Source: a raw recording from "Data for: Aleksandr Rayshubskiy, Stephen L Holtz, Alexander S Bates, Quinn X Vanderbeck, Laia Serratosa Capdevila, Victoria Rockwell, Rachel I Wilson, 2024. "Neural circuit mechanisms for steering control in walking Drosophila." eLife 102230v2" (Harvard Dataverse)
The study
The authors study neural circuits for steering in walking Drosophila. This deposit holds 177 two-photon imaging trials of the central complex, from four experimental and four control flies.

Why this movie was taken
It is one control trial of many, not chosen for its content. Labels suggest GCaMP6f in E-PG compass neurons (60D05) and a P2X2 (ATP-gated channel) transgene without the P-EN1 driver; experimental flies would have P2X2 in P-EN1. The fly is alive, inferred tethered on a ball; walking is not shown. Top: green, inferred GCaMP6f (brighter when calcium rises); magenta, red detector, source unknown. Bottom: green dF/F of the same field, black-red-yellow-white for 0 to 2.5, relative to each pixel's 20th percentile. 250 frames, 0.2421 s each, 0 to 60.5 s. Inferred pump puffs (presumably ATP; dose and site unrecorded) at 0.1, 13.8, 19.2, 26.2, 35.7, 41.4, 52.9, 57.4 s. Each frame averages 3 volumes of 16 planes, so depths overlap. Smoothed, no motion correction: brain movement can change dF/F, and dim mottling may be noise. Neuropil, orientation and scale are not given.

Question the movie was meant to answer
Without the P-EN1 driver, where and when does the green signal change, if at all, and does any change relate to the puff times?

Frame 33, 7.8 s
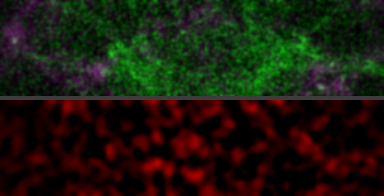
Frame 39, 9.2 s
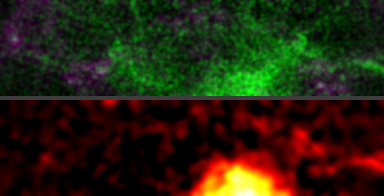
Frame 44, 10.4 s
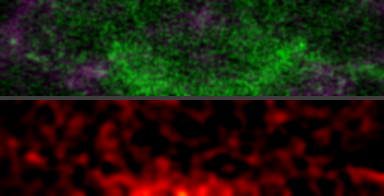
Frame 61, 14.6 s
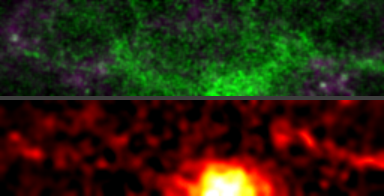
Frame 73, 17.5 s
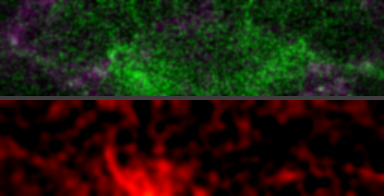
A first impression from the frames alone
E-PG activity changes from swinging back and forth to repeated travel in one order at about 30 s. Frames: until about 29 s activity swings across the midline between the first side and the margin (to the margin by 4.9, 14.6, 22.6 and 28.7 s; back by 10.4, 17.5 and 24.8 s), without a strong deep peak. Afterwards the order margin, deep site, first side recurs: 29.2/30.4/32.1 s, 37/39.6-41.1/41.8 s, 49.1/49.9/50.3 s and 54.9/55.9/57-58.6 s. Another margin then deep step occurs at 43.7/44.7 s, and a joint one at the end. Weak far arcs at 41.3-41.8 and 56.9 s suggest that some of these are laps. Established: E-PG bump position follows turning, so one-way laps would accompany net rotation. Inference: the fly changed from alternating turns to turning mainly one way, or the network acquired a one-way drift. The notes describe the path but not a change of regime. The far-arc link is faint, the sites light together at 39.4 and 48.4 s, and some activity may pass outside the field.

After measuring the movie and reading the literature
Compass activity gradually extends into a silent sector
In one recording of one control fly, compass-cell activity that returned to the same part of its ring every 4 to 8 seconds shifted gradually along the ring and entered a previously silent sector from 30 seconds; a sudden switch of movement pattern and complete one-way laps are not shown.

E-PG cells carry a fly's heading as a bump of activity on a ring. The first reader proposed that in this control trial the bump stopped swinging back and forth at about 30 s and began travelling one way. The decisive tests cannot be run: walking is not in these files, the ring is cropped, and net unwrapped rotation after 30 s ranges from -313 to +759 degrees with analysis choices.

What is seen is narrower. The deep site is silent for 29.5 s and then active after 5 of 5 margin bouts, having followed 0 of the first 4. The stalk and gall-side tract brighten too, and the image shifts by at most 0.15 px between halves, so movement is an unlikely cause. One deep event of five is clearly continuous from the right side through deep site and far arc to first side (39.5-42.4 s). In four of five the margin is dark before the first side next peaks, though the first-side peaks are weak and up to 2.9 s late.

An abrupt switch is not supported. Margin bouts recur at 4.4-7.7 s intervals throughout, and their centre shifts from x 231 to 254 over nine bouts. A straight line beats a step at 30 s in 6 of 6 variants, and a jump added to the line is only 0.1-2.2 px. Against this, the first bout carries much of the early slope, deep peaks are uneven rather than steadily rising, and the centroid in a cropped strip is only a proxy for angle.

Complete laps are also not shown. The strip between first side and margin is nearly dark in the last four returns, but trial 7 has similarly dim entries in 6 of 9 bouts, so that does not exclude laps. Depth averaging and cropping could hide part of the path.

The pattern appears in one trial of one fly. In two sister trials, 15 margin bouts never recruit the deep site and show no significant shift. Puffs came close before margin bouts here (p 0.026 uncorrected) but were at chance in both sister trials, and none fell between 26.2 and 35.7 s. Fly 17 follows a similar path after 3 of 5 puffs, judged by eye.

The nearest paper opened, PMC5440168, reports bump movement with turning and slow drift; the source says bumps often move and analysed only trials that were still before the puff. What is left as new is the form of the drift in this trial. Its cause is untested, and one-way turning remains possible.

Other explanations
(a) True change to mostly one-way travel near 30 s (about 20%; can coexist with the gradual shift). For: 4 of 5 deep events reach the first side with the margin dark, one through the far arc; deep-to-first-side lag 1.7 s, r 0.59 late. Against: the margin shift starts before 30 s; the last 4 returns to the margin leave m1 nearly dark, though trial 7 shows that dim m1 is not decisive; net phase is unstable. (b) Jumps across the ring for some legs (can coexist with either). For: first side and deep site are lit together at 41.4-41.6 and 49.9-50.6 s. Against: indicator decay and 0.24 s frames can produce the same; 39.5-42.4 s is continuous. (c) Brain movement or focus change (about 3%): image shifts are too small and site order within bouts needs another cause. Slow axial change is not fully excluded. (d) Puff effect (about 5%): no puff between 26.2 and 35.7 s. Against dismissing it: in this trial puffs precede margin bouts closely (mean 1.5 s against 3.1 s expected, p 0.026 uncorrected), but trials 2 and 7 are at chance (p 0.53, 0.50). (e) Averaging: 16 depths and 3 volumes are merged, the lower ring is cut off and the movie is a single 60 s excerpt. This can merge or hide path segments and make fast travel look like jumps or joint lighting; it is unlikely to create new deep activity or the gradual shift. A centroid in a cropped strip is not a ring angle.

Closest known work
Nearest: PMC5440168 (Turner-Evans 2017; passages opened). Same: E-PG bump moves around the ellipsoid body as the fly turns in darkness, with slow drift and larger low-frequency shifts between bump and heading. Differs: walking was measured there; here the passages leave as new only the form seen in one trial, recurring bouts whose range shifts gradually into a silent sector. PMC12279373 (source, opened in part): says control bumps often move. PMC10881393 (opened in part): variable heading-to-bump offset and FC2 goal-bump drift, not this pattern. PMC5306390 (not opened): model of ring-attractor dynamics, related only.

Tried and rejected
Unwrapped phase as a test of net rotation: late value changes sign with baseline and clipping. Step at 30 s in the margin centroid: loses to a line in 6 of 6 variants. Dark m1 as proof against laps: weakened, since trial 7 shows similarly low values. Lag asymmetry: supports late deep-to-first-side order, cannot separate laps from jumps. Puff locking: p 0.026 uncorrected here, chance in 2 of 2 sister trials. Image shift: too small. Searches for swing-to-loop changes and bump flow or jumps gave no match; two others covered drift and circuits.

